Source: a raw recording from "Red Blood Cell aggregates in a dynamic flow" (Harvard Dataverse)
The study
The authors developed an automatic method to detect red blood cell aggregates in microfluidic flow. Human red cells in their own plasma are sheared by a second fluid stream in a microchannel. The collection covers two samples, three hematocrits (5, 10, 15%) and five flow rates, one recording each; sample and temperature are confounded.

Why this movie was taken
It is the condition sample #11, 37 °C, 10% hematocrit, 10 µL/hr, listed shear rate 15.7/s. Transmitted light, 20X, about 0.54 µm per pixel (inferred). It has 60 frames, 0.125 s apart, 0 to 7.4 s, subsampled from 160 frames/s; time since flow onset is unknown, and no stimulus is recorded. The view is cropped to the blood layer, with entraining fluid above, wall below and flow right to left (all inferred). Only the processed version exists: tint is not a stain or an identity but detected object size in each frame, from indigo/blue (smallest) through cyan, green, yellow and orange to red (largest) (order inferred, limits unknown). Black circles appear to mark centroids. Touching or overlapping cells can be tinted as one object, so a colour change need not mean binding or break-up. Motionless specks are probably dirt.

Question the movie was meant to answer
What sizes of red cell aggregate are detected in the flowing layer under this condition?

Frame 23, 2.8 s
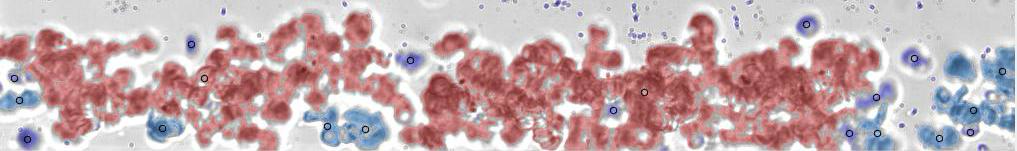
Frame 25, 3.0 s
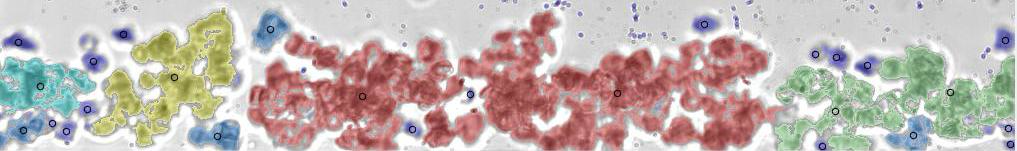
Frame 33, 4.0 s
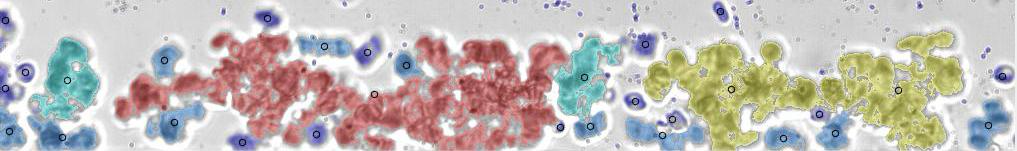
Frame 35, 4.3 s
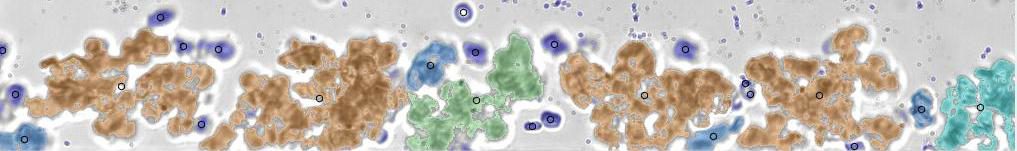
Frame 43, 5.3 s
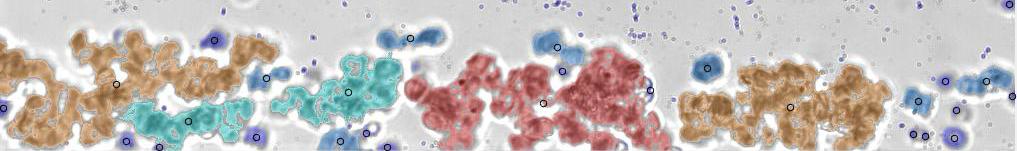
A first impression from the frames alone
A ring-like fringe object moves about 2.4 times faster than a fringe cell at almost the same distance from the wall. Seen: one object with a bright centre crosses most of the view at almost constant speed, about 12.7% of the view width per interval (about 69 µm, or 550 µm/s, on the inferred scale). Over the same period a darker fringe cell, only about 3 µm nearer the wall in projection, moves about 29 µm per interval, and clusters move about 25 to 28 µm. Established: flow in a shallow channel varies with depth, and an out-of-focus red cell can look like a ring. Inference: the ring is near mid-depth, while many sharper cells and clusters lie near the floor or ceiling. The notes missed this fastest stream. Using it, the speed difference across the layer would give a gradient of very roughly 7/s rather than 3/s, closer to the listed 15.7/s. Much of the imaged aggregate population may then be a slow near-surface population, possibly sedimented. The object's identity as a red cell is not proven.

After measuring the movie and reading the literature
Two red cells outpace neighbours at same height
In one blood-flow movie two ring-like red cells each moved more than twice as fast as a dark cell that looked about equally far from the channel wall, most likely because the cells lay at different depths, which were not measured.

What argues against a broad claim comes first. Depth was never measured, and the decisive tests need raw recordings and a focus calibration. The best proxy failed: across automatic tracks, sharper cells are not faster once height is allowed for. Pale cells are not faster in 15H_Q5 (10 tracks against 24; medians 27 and 29 px per frame), nor is the single pale track at 7.5 uL/hr.

The reported event is nevertheless real. A ring-like cell crosses the view at 129.5 px per frame while a dark cell 1-4 um closer to the wall in projection moves at 53.9 in the same frames. A blind tracker found the ring, with no false tracks in the opposite direction. It turns nearly edge-on and back, as a red-cell disc would. Near the opposite edge of the layer I found a second pair: a ring at about 47 and a dark cell at 21.5 px per frame. So the difference holds in 2 of 2 simultaneous, height-matched pairs. A third ring has no partner and is not unusual for its position. At 7.5 uL/hr a fringe ring averages 84 while a dark object about 20 px nearer the wall moves about 24, a similar event without matched height.

Lateral position and drift do not explain pair 1. Drift is large over the movie, but the cells share frames, and dark cells farther out are slow. Depth is the best remaining cause. The companion paper gives a 60 um deep, 110 um wide channel and overlapping planes. A calculated profile, assuming 10 uL/hr in total, places the dark fringe cell 3-4 um from floor or ceiling and the ring 8-12 um. It gives an in-plane slope of 13/s at mid-depth, near the listed 15.7/s, and about 3/s near a surface, which would explain the reader's low apparent shear. The model ignores the viscosity step and depends on the flow-rate definition. The ring's slow flipping suggests a place nearer mid-depth than its speed does; that conflict is unresolved.

That much of the aggregate population is near-surface, perhaps sedimented, remains a possibility that was not counted or tested. Projection cannot create unequal speeds, but it does make cells at different depths look adjacent.

The principle is known: near-wall and out-of-focus cells lower measured blood velocity (PMC3447936; PMC4065105). The nearest paper, PMC6053157, admits overlap but, in the passages read, does not compare cell speeds with mid-plane shear. What is left is two pairs and a caution. The linked 2017 paper could not be read.

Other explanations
1. Lateral velocity profile or interface wobble: about 4%. Against: pair 1 is simultaneous and about 1-4 um apart, with the slower cells C and D farther out.
2. Mistracking or 8 Hz aliasing: about 3%. For: no raw frames; ring E is hidden for two frames. Against: ring A has constant speed, continuous shape, zero opposite-direction tracks.
3. Dark objects are doublets or stacks slowed by size or contact with neighbours: about 6%. For: B is 434 and F 386 px against 252 for ring A. Against: C and D are 265-269 px (clipped) and also slow; a free doublet at the same depth should nearly follow the flow (established knowledge).
4. Slow cells touching or rolling on a surface: about 5% as a separate cause; mostly a variant of depth. For: speeds fit 3-4 um depth. No contact was seen.
5. Flow drift: about 2%. Large over the movie, but pair 1 is measured in the same frames.
6. Ring is a bubble, ghost or white cell: under 5% as an identity rival, and it would leave the speed difference. Against: disc-like flip; dumbbell edge-on view of ring G.
7. Pale centre marks speed or mid-depth in general: not supported. In 15H_Q5 medians are 27 pale and 29 dark.

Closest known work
Nearest: PMC6053157 (opened, parts). Same group and set-up; admits overlap in different planes but treats it as a size problem. Left as new: individual speeds in 2 simultaneous pairs, and a calculated, untested warning about pairing those sizes with mid-plane shear.
PMC3447936 (opened, passages): red-cell PIV underestimates flow, by up to 50%, because out-of-focus near-wall images contribute. Same mechanism; averaged correlation in embryonic vessels, not tracked cells.
PMC4065105 (opened, passages): 50 um channel, says depth averaging likely causes significant underestimation and corrects for it; assumes negligible sedimentation.
PMC9099138 (opened, passages): review warning of out-of-focus particles and large depth of correlation.
PMC8767062 (not opened, abstract only): flip-flopping red cells in shear.

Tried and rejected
Edge sharpness as a depth marker: no correlation with height-corrected speed (rho 0.00, -0.10, -0.01, 0.27 in 10H_Q10, 10H_Q7.5, 15H_Q5, 10H_Q35; all p above 0.4), so my first argument that ring cells are sharper is withdrawn. Paleness: rho 0.45 (p 0.012) in the main movie, -0.07, 0.12 and -0.48 in the others (p above 0.15). Ring K: not clearly abnormal. The ring-template detector found only ring A as a fast ring and missed rings E and G, so its blanks are not evidence of absence; the blob tracker also missed E and G. Patch tracking of the textured clump and dark object H at 7.5 uL/hr failed; those positions are by eye. Row correlations have low peaks and are used only for drift. The 154-pair comparison in 15H_Q5 reuses tracks and mixes times.

Could the projection or excerpting have produced it? The two-dimensional projection cannot create the speed difference, but it makes cells at different depths look side by side; that is the proposed explanation. Subsampling to 8/s could hide an identity swap, made unlikely for ring A but less certain for E. The tint does not enter the ring E positions, measured on an untinted cell; tint and centroid marks could affect paleness and area values. No averaging was done by the authors in the exported frames as far as the record says.

